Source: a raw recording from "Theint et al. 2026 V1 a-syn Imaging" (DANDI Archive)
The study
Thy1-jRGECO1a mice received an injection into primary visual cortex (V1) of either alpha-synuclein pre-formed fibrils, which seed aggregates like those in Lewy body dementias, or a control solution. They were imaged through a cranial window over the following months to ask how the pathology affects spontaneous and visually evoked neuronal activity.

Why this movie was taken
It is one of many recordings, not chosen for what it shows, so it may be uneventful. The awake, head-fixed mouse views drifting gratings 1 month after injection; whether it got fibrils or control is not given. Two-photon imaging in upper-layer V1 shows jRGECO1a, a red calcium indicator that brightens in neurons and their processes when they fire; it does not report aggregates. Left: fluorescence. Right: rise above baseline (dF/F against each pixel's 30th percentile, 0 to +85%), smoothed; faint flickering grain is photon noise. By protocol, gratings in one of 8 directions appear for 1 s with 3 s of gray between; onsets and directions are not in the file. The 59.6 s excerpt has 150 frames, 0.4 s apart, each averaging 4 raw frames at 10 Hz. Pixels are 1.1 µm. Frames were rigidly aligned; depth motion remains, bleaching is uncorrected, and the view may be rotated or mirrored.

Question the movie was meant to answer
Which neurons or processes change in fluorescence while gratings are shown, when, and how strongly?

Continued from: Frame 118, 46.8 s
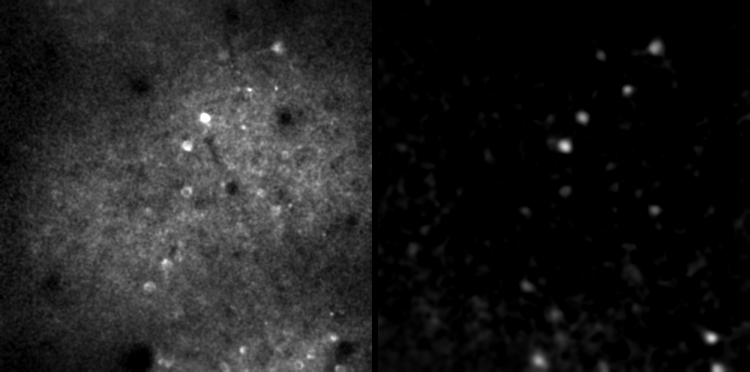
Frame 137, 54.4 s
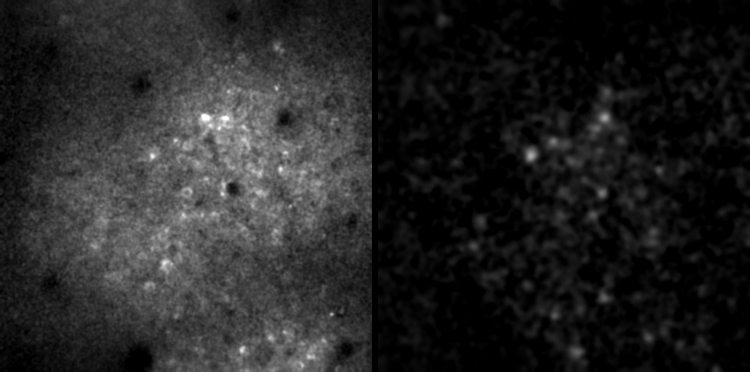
The network hands activity across the field, falls almost silent, then recruits a new, loosely timed group. By 48.0 s the soma above the ring-shaped one is weak, as calcium clearance predicts once firing stops, while the soma below the upper-right gap and a lower cell are raised. That right-hand soma fires in bouts, strongly at 48.4-48.8 s, when a second soma to its right joins, and again at 50.0 s, two grating cycles after its 42.0 s flare. From 50.4 to 51.2 s almost every cell and the neuropil sit at or below baseline, the deepest and longest silence so far, probably a pause in shared input.

Neuropil recovers at 52.0 s, mainly over the left and lower centre, as the lower soma that fired at 32.0 s flares, so the drive is probably local. It fades by 53.2 s, when a soma below-left of the upper-right gap flares and two cells flanking the upper of the adjacent bright somata rise. At 54.0 s a cell beside the central gap and, weakly, the soma below the upper-right gap rise. By 54.4 s only modest rises remain, led by a left-hand soma and the upper-centre cell's neighbour. The ring soma rises moderately at 52.4 s without its lower neighbour.

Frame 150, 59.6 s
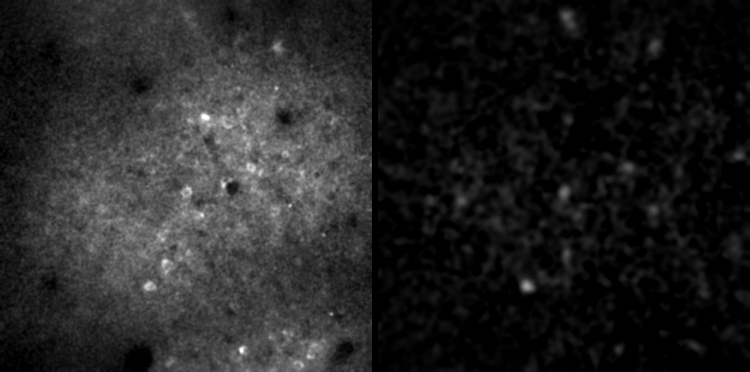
The network recruits one ensemble around the centre and right, then breaks into sparse, changing groups. At 54.8-55.2 s neuropil there rises with many somata, and a lower-edge soma nears the top of the display range, consistent with shared input or arousal confined to part of the field. Most of this weakens by 56.0 s, but cells beside the central gap and below the upper-right gap stay raised through 56.4 s and are still visible at 56.8 s, so they probably kept firing.

The upper-centre cell flares at 56.4 s as neuropil peaks and keeps part of its rise through 57.2 s as the neuropil falls and recovers. A field-wide rise at 57.6 s brings up far-right and lower cells. Cells near the central gap lead at 58.0 s, as at 34.0, 38.0 and 54.0 s, all on one 4 s grid. The field is then nearly silent at 58.4-58.8 s apart from a right-hand soma.

By 59.6 s the cell below-left of the lower bright soma rises, four cycles after its 43.6 s flare, and the ring-shaped soma rises modestly, without a clear response from its lower neighbour. Their coupling is therefore not obligatory. The 4 s repeats support visual drive in these cells, but without grating onsets no single event can be assigned.

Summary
Spiking opens calcium channels in these V1 neurons, and jRGECO1a brightens with the calcium that enters, then fades as the cell clears it. Activity stayed sparse and kept moving between small groups, but a 4 s rhythm, the period of the gratings, ran through it. Near-silent spells (17.6, 38.4, 50.4-51.2, 58.4 s) separated short-lived ensembles (7.2, 18.8, 39.2, 55.2 s). Most somata flared for one to three frames, although the small soma between the upper-centre cell and the ring-shaped one stayed strong from 45.6 to 46.8 s, as it had more briefly at 14.4 and 20.0 s. The ring-shaped soma and its lower neighbour flared together at 7.2, 18.8, 36.0 and 39.2 s, but the ring soma also rose alone, at 5.6, 11.2 and 52.4 s. Neuropil rose and fell by a few percent, on average with two peaks in each 4 s cycle. Its abrupt losses (20.8, 40.0, 46.8 s) fit the end of shared input and fast clearance (half-decay 110-180 ms in V1 of Thy1-jRGECO1a mice, PMC6181368); small fixed structures showed no consistent loss of focus. No lasting change in network state was evident, and activity says nothing about treatment.

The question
The movie answers much of this. About a third of its 80 most active spots repeat at 4 s beyond chance, none at 3.2 or 4.8 s, and almost none do so in two recordings of the same mouse without gratings, made a month later. So the gratings, or behaviour time-locked to them, shape this activity. Cells prefer different points of the cycle, counted from the start of the clip. The soma below the upper-right gap (2.0, 6.0, 10.0, 18.0, 30.0, 38.0, 42.0, 50.0 s) and cells beside the central gap peak at about 2.0 s. The upper-centre cell peaks at about 2.8 s, with many extra flares. The ring soma and the cell below-left of the lower bright soma peak at 3.2-3.6 s. Each skips cycles and also fires off-beat; direction preference and spontaneous activity could explain that. Other active cells, such as the top neuron, show no clear lock. The strongest rises approach or reach the +85% display ceiling, so their true peaks are unknown; the average neuropil swing is about 5%. Onsets, directions and locomotion are absent, so latency, tuning and single responses cannot be assigned.

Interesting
1. The ring-shaped soma and its lower neighbour co-fire far more than their shared 4 s rhythm predicts (correlation 0.63, against 0.18 when cycles are shuffled), yet can dissociate. They may share direction preference or be synaptically connected. I am confident of the coupling, much less of its cause. Sorting cycles by direction would test tuning; paired recording would test connection.

2. Two groups of locked cells peak 1.2-1.6 s apart. With a 1 s grating they could be responding to its onset and offset, but this is a guess. Logged stimulus times, or gratings of varied duration, would decide it.

3. The upper-centre cell has high resting fluorescence yet flares often, sometimes over low neuropil (6.8, 38.8, 41.2 s). It could have high expression, raised resting calcium or an unusual cell type. I am fairly sure it is active, unsure why it is bright. Lifetime imaging with a suitable calcium sensor, or post-hoc identification, could separate these.

4. A small punctum toward the lower-right edge stays bright throughout without a clear rise. It may be lysosomal indicator, known for jRGECO1a (PMC4846379), or autofluorescent lipofuscin; this is a guess. Spectral imaging and LAMP1 staining would distinguish them, and fibril and control mice could then be compared.

